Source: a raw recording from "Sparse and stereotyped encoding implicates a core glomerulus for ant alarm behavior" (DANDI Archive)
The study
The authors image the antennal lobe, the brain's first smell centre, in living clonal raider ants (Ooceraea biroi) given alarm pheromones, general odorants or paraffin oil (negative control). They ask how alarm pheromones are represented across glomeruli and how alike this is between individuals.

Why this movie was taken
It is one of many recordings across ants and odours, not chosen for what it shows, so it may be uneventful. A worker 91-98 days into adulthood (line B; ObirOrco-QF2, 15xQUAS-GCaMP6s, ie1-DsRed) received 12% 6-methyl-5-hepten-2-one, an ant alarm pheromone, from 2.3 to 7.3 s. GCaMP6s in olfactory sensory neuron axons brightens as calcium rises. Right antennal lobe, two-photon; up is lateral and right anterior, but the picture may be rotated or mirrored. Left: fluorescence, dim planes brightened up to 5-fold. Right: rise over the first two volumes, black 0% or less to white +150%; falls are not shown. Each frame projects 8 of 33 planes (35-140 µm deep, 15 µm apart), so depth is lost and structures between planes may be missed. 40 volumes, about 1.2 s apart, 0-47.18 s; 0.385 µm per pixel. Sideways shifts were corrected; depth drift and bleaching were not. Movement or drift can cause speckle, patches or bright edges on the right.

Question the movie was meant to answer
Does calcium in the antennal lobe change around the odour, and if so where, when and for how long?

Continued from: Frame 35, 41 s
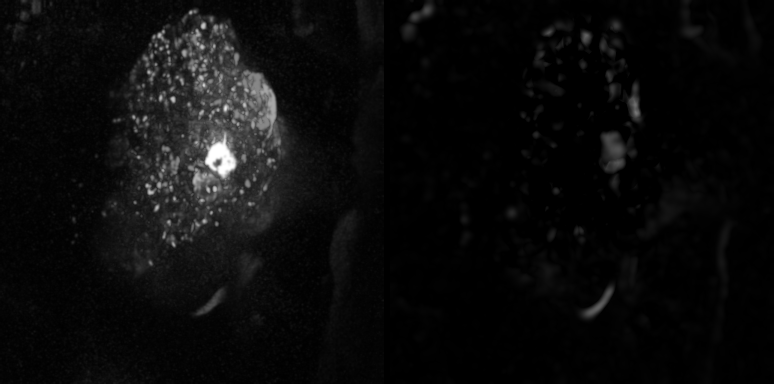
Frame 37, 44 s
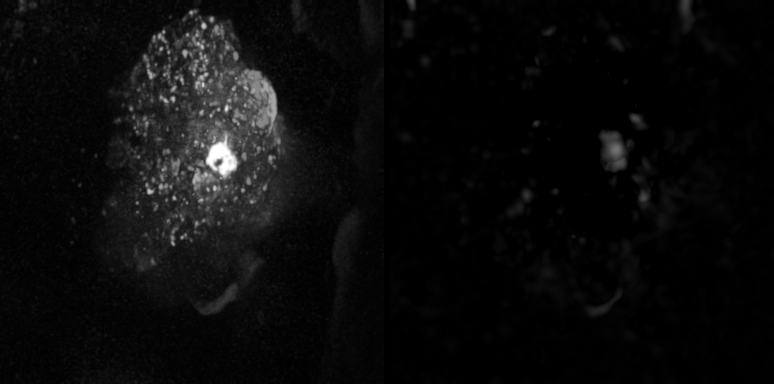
The lobe settles again after the 41 s movement, and clearing the clutter uncovers no lingering response in the posterior-lateral OSN terminals about 37 s after the valve closed. Specks fade across the lateral half through 42 s and are nearly gone by 44 s, yet the notched patch does not reappear. Calcium there is therefore probably near baseline, provided that glomerulus is still in the imaged planes.

The strip along the large anterior glomerulus shrinks back to the small spot while the rest of that glomerulus stays unfilled, again fitting a border that moves out and returns. New fragments appear near the lobe's anterior edge, medial to that spot, but they are too small and brief to call recruited terminals.

The brighter deep glomerulus keeps its rise and dark line, with a slightly brighter centre at 44 s. That change is no larger than its earlier fluctuations, so the plateau continues, still more than 20% above rest and showing no clear decay.

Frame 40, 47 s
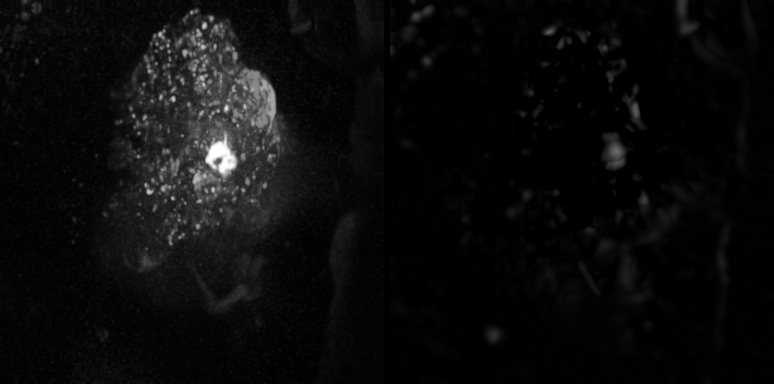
The recording ends with the posterior-lateral OSN terminals still apparently near baseline, about 40 s after the valve closed. A small fragment brightens at the lobe's posterior edge at 45 s but is gone a volume later, and the notched patch never returns.

The brighter deep glomerulus dims unevenly on the rise map at 46 s: its lateral part fades while the wedge medial to the dark line holds, and its centre recovers by 47 s. Its total fluorescence stays 20-23% above rest, so a brief depth shift is likelier than calcium removal and re-entry, and the structure medial to the lobe also turns from branches to a curve and back to a fork. At 47 s, specks return across the lateral half and the strip reappears along the large anterior glomerulus, again without filling it.

Overall, the movie supports a sparse input response with two different time courses. The posterior-lateral terminals respond during the odour, by 5 s, weaken after it ends and largely fade by about 21 s. The deep glomerulus rises only after the odour, from about 10 s, and is still raised at the end; movement distorts its outline, but a slow, lasting calcium response probably underlies it. Weak or between-plane responses could have been missed.

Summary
Olfactory sensory neurons (OSNs) carry smell information from the antenna to the glomeruli. When they fire, calcium enters their terminals, and GCaMP6s reports this input to the lobe. At rest (0 s), a few glomeruli are much brighter than the others. Two small groups of terminals probably responded to the alarm pheromone, with different timing. A compact, notched posterior-lateral patch appeared at 5 s, rose by 45-49% until the valve closed at 7.3 s, fell to about 28% by 11 s and was only a faint smear by 21 s.

The brighter glomerulus of the deep pair rose only after the odour, from about 10 s, and stayed at least a fifth above rest from 12 to 47 s while the lobe as a whole dimmed. Lobe movement at 21 s and 30-35 s changed its outline on the rise map, but its fluorescence hardly followed. The strip along the large anterior glomerulus at 31-33 s vanished as the lobe moved back, and was probably a shifted border.

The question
Yes, calcium probably changes in two places. Near the lobe's posterior edge, in its lateral half, it rises by 5 s (about 2.5 s after odour onset), weakens once the odour ends and largely fades by 21 s; the frames at 5, 6 and 11 s show this best. In the brighter deep glomerulus it rises from about 10 s and lasts to the end (11, 15, 24, 29 and 47 s). Other recordings from the study support both. In a repeat of this odour in the same ant, the posterior-lateral area rises during the odour and the same deep glomerulus rises from about 11 s and stays up. In two other ants, one similarly placed glomerulus rises from about 6-11 s and stays up. With another alarm pheromone, 4-methyl-3-hexanol, this ant's deep glomerulus does not rise and a different one, just posterior to the large anterior glomerulus, responds instead. Movement makes exact sizes unreliable, no oil control was compared, and decreases and between-plane responses are not shown on the rise map. No broad activation is seen, as in earlier work on clonal raider ants, where two other alarm pheromones activated only a few glomeruli [PMC11265976].

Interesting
1. The deep glomerulus responds late and keeps its signal for some 40 s after the odour. Odour may clear slowly from the sensilla, its OSNs may keep firing, or calcium stores in the terminals may contribute, as in flies given 5 s odours [PMC3226658]. I am fairly confident of the response, not of its cause. Recording antennal spikes while measuring odour delivery, and blocking store release, would help.

2. The deep pair diverges: the dimmer neighbour fades from about 5 s, by 13% at 7 s, before the brighter one rises. It fades similarly in the same-ant repeat, but not during the other pheromone. Odour-evoked inhibition of its terminals is therefore possible, though movement or bleaching could contribute; my confidence is low to moderate. A calcium-insensitive marker in the same axons, finer depth sampling and GABA-receptor block would test it.

3. The structure medial to the lobe repeatedly changes between curved and branched shapes, starting before the odour. It could be trachea or gut-associated tissue moved by muscle or haemolymph pumping. The motion is clear, its identity a guess. Faster imaging with a tissue stain and monitoring of body movements could identify its source.

